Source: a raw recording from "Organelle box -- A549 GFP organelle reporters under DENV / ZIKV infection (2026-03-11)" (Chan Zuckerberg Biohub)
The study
Live A549 human lung adenocarcinoma cells, each well carrying one GFP-tagged organelle marker, were imaged in 3D every 6 h on a spinning-disk confocal in two uninfected wells, a Dengue-virus well and a Zika-virus well. The collection allows organelle reporters to be compared across these conditions. Filming began a few hours after virus was added to the infected wells; no dose is given.

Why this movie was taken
It is one uninfected control field, from well B4. Left panel: GFP-tagged RPL36 (ribosome marker), a maximum projection that may not span the whole cell depth, reduced in size, gamma 0.7, fixed contrast; the brightest parts can saturate. Right panel: label-free phase of the same field, one plane. Scale 0.353 µm per pixel. Only 4 frames, at 0, 6, 12 and 18 h after the first, so cells can move, divide or detach unseen between frames. There is no correction for bleaching, drift or focus. Machine-predicted nucleus and membrane channels are not shown. Fields of one well may overlap and are not independent replicates. The field was not chosen for what it shows and may be uneventful.

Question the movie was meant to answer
Without added virus, how do the RPL36 signal, its distribution within cells, and the cells' shape, number and position compare across the four time points?

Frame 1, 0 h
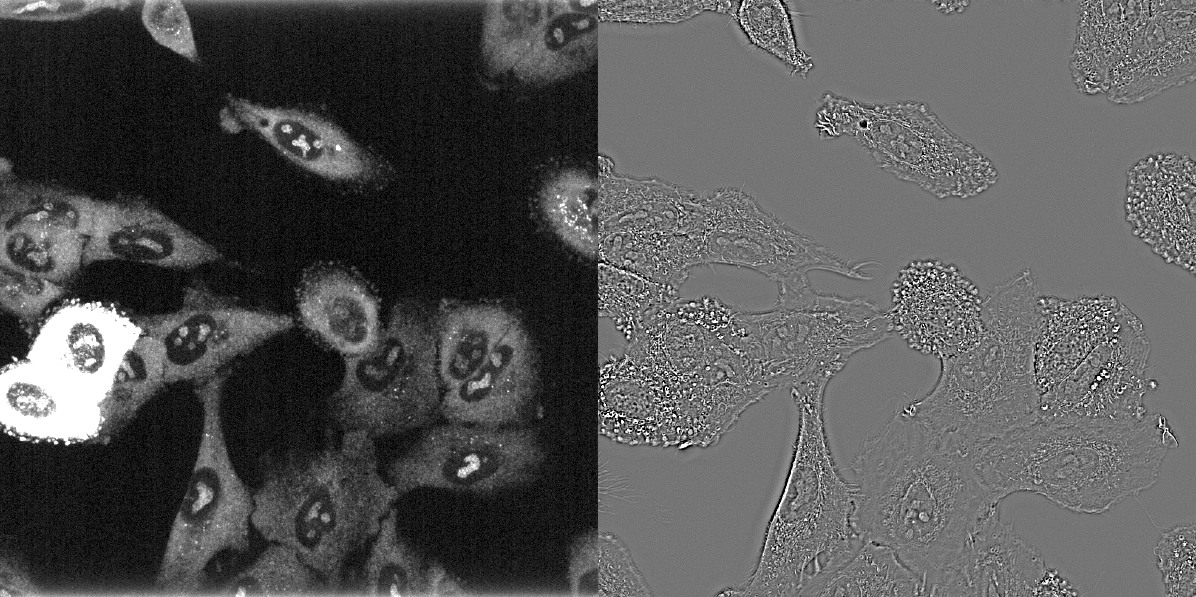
RPL36 is a protein of the large (60S) ribosomal subunit, so its GFP tag traces ribosome production and use in these A549 lung carcinoma cells. In general, the protein is made in the cytoplasm, imported into the nucleus and joined to pre-60S particles in nucleoli; the subunits are then exported to translate mRNA. Dengue and Zika viruses depend on host ribosomes, so this virus-free field shows how far the reporter and cells change on their own over 18 h.

Most cells look like interphase cells making ribosomes: RPL36 fills the cytoplasm, is sparse in the nucleoplasm, and is concentrated in one to several rounded or elongated nucleoli per nucleus. The tag alone cannot separate assembled ribosomes from free protein. Small cytoplasmic puncta in some cells are of unknown identity.

The cells are subconfluent, with spread, spindle-shaped and tapered forms joined in loose islands beside open substrate. One compact, round cell with a rough surface still shows a nucleus, so it may be weakly spread, stressed or nearing division. Two adjoining nuclei lie in cytoplasm so rich in signal that it saturates, probably from higher reporter expression; the cells' beaded margins leave stress possible. Another close pair of nuclei belongs to two neighbouring cells, because a boundary runs between them; one of the two is still rough-surfaced while its partner is flatter. They could be recent sisters, but their birth is not seen.

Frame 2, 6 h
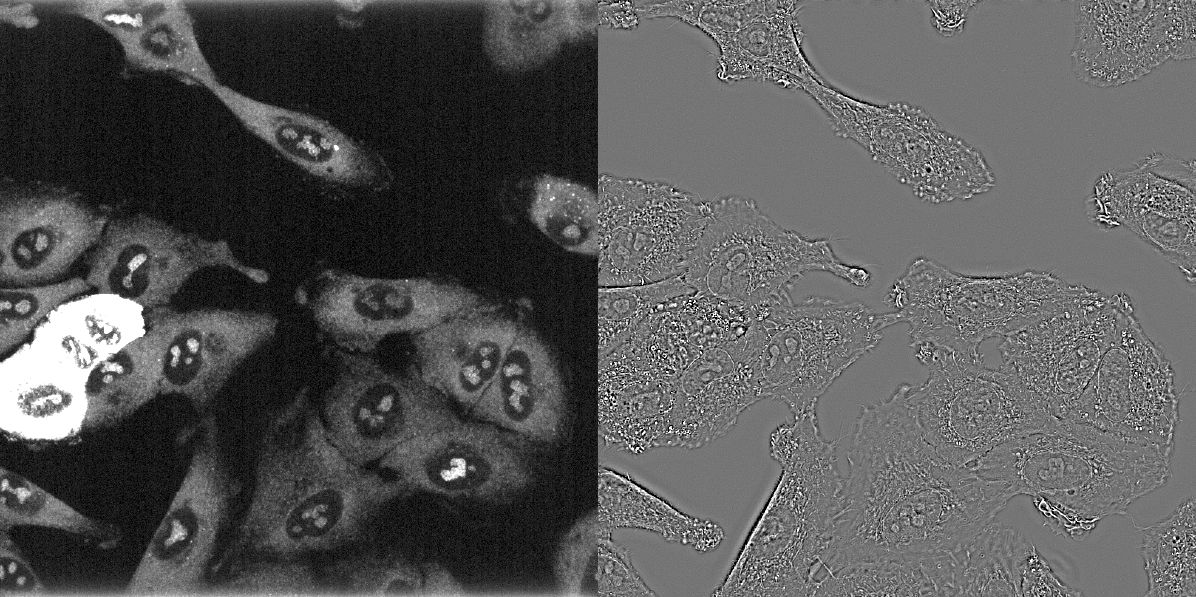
Without virus, the cells are spreading and migrating while RPL36 keeps its pattern: strong in nucleoli, sparse in nucleoplasm and abundant in cytoplasm. Individual nucleoli change shape or orientation, but none disperses, so ribosome assembly probably continues.

The compact central cell appears to have flattened into an elongated cell with one nucleus, and a rounded cell at the field's edge has begun to spread behind a ruffled margin. This favours incomplete adhesion over imminent division. The rough-surfaced cell of the close pair has smoothed too, and so have most of the saturated cells' beaded margins, weakening the stress reading. Actin-driven spreading probably underlies these changes. An isolated cell now reaches neighbours through a long process, while other cells have entered from the field's edge.

One saturated cell has probably divided. Where it held a single large nucleus of about 205 µm², two smaller, closely paired nuclei of about 93 µm² each now lie, while the lower nucleus keeps nearly its former size (about 167, then 179 µm²). Two matched nuclei, each nearly half the original in area, make a chance arrival of another bright cell less likely, though the division itself falls in the unseen interval.

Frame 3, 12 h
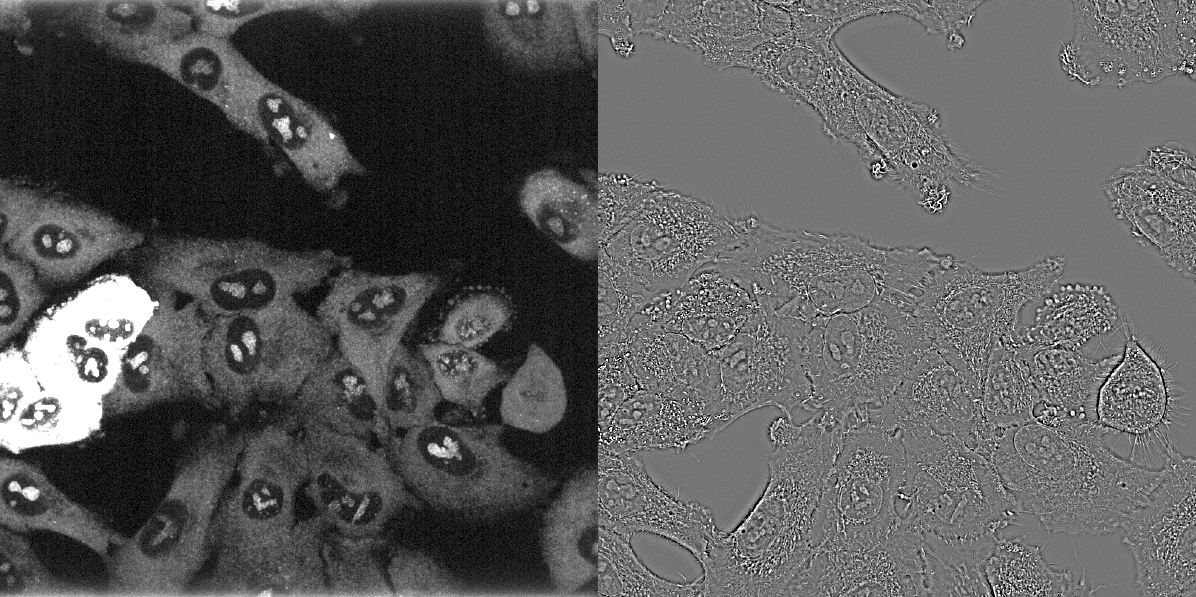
The uninfected cells keep growing and closing gaps, and at least one is now in mitosis. At the island's outer edge, a teardrop-shaped cell held by retraction fibres has lost its nucleus and nucleoli, and RPL36 is mixed almost evenly through it. The exception is a central bar about 10 µm long and 3 to 4 µm wide where the signal is roughly 30% lower, and phase shows a coarse band in the same place. This is best read as a metaphase plate: the envelope has broken down, nucleoli have disassembled, and condensed chromosomes displace ribosomal protein. No DNA marker confirms it.

Beside it, two adjoining small cells have nuclei filled with many small nucleolar bodies, as expected of recent daughters rebuilding nucleoli around ribosomal DNA. One is compact with a beaded margin; its nucleoplasm looks hazier than its partner's but is still dimmer than its cytoplasm, so import and exclusion seem at least partly restored. The adjoining pair seen there at 6 h could be the parents of these cells and of the mitotic one, but the interval hides the lineage.

The saturated group now shows four nuclei, from another division or a cell entering at the field's edge. One upper nucleus has a small attached lobe or micronucleus.

Cells from both sides have spread across the central gap into contact. A cell with a bilobed nucleus seems to have travelled about 40 µm to do so, if matched correctly by nuclear shape. Most cells still concentrate RPL36 in nucleoli and exclude it from nucleoplasm, so ribosome production probably continues.

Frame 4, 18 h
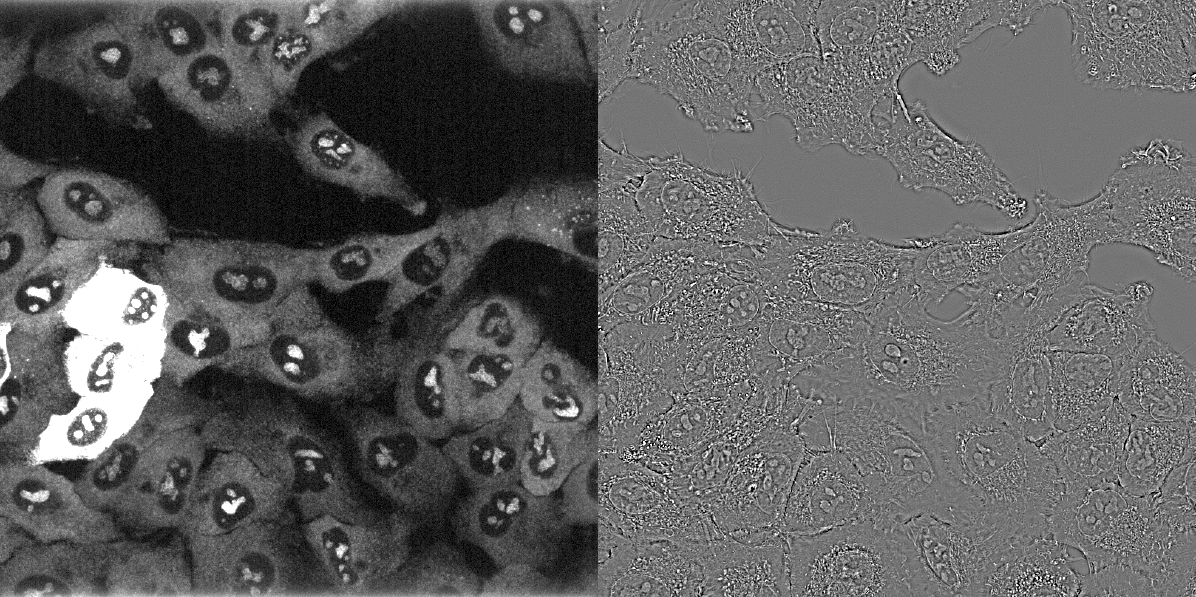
The uninfected population is becoming more crowded while keeping its ribosome-producing pattern. Cells now cover roughly 69% of the field, up from about 56%, and more nuclei occupy it. Thin cytoplasm has spread across much of the gap below the saturated group, and cells near the field's edge have joined the main sheet. Migration and division probably both contribute, since cells can enter between frames.

At the island's outer edge, the metaphase-like cell can no longer be identified. A compact cluster occupies that region, and its nuclei show distinct nucleoli and dark nucleoplasm. This fits daughters that have rebuilt nuclear import and fused small nucleoli into larger ones, though replacement by migrating cells remains possible. One cluster cell holds a second, small round nuclear body beside its main nucleus, about 6 to 7 µm across and with its own nucleolus-like core. It is probably a large micronucleus or nuclear fragment, perhaps from a faulty division, though which division cannot be told.

In the upper island, two neighbouring cells now have nuclei dotted with tiny RPL36 bodies around larger nucleoli. They resemble nuclei rebuilding after mitosis, so division there is possible too.

The saturated group still has about four nuclei, one at the field's edge, so no further division is evident. Its cells have elongated and partly separated. The middle nucleus now has a tapered extension where a small body was attached, favouring a nuclear lobe over a micronucleus.

Thus movement, growth and nucleolar reshaping occur without added virus, while RPL36 remains nucleolar and cytoplasmic.

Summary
Ribosomal proteins such as RPL36 are made in the cytoplasm, imported into the nucleus and built into large subunits in nucleoli, then exported for translation. The tag marks these compartments but does not measure ribosome production. At 0 h, most of these uninfected A549 cells hold RPL36 in nucleoli and cytoplasm, with little in nucleoplasm, and sit in loose islands with a few compact, rough-surfaced cells. By 6 h the rounded cells have probably spread, and one saturated cell has probably divided: its nucleus of about 205 µm² is replaced by two of about 93 µm². By 12 h cells bridge the central gap. One teardrop-shaped cell on retraction fibres has mixed RPL36 throughout except in a central bar, best read as a metaphase plate, beside two small cells with fragmented nucleoli. By 18 h that region holds a compact cluster with distinct nucleoli, as expected if daughters rebuilt them, though the lineage is unseen; one cluster cell carries a probable micronucleus. Spreading, migration and division have turned the islands into a nearly continuous sheet across the lower field, while open substrate remains above.

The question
The movie answers it partly. All four frames show the same RPL36 distribution in most cells: concentrated in nucleoli, abundant in cytoplasm and sparse in nucleoplasm. The clearest exception is the metaphase-like cell at 12 h. Individual nucleoli change number and shape. Covered area rises from about 42% to 47, 56 and 69% of the field, and visible nuclei from about 23 to nearly 40, while cells flatten, shift and make contacts. Two other uninfected fields gained cover by a similar factor (1.6 to 1.8). Division and entry from outside cannot be apportioned at 6 h intervals. Outside the saturated cells, median signal per unit cell area stays within about 4%, against falls of 11 to 13% in those two fields, so no change in RPL36 level is evident here. Total RPL36 per cell remains unresolved because the brightest cells saturate, cell thickness changes and bleaching is uncorrected. One field cannot represent the well or show any viral effect.

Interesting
1. The saturated cells keep their nucleoplasm darker than their cytoplasm in every frame, yet that nucleoplasm is at least twice as bright as in ordinary cells. Exclusion may therefore simply scale with expression, although out-of-focus cytoplasm could add haze. In HeLa cells, unassembled ribosomal proteins are degraded in the nucleoplasm, and proteasome inhibitors raised nuclear RPL27-GFP by about 80% within 4 h (PMC1885954). Whether such clearance works here is a guess; unsaturated imaging with brief proteasome inhibition would test it.

2. The saturated group stays bright while its nuclei rise from two to about four. High expression may be inherited, for example through transgene copy number. The halving of nuclear area makes the first division likely; the later nucleus could have entered at the edge. Imaging every 10 minutes, then sorting and regrowing bright cells, would test this.

3. Nucleoli change from many small bodies to fewer, larger ones where the 12 h cells give way to the 18 h cluster. This could be nucleolar fusion after mitosis: human nuclei begin with about ten nucleoli that later merge, each fusion taking hours to round up (PMC6879204). Confidence is moderate, since mitosis is seen beside them but the cells cannot be matched. Fast 3D imaging with DNA and fibrillarin markers would test it, and RNA polymerase I inhibition would show whether rRNA transcription is needed.

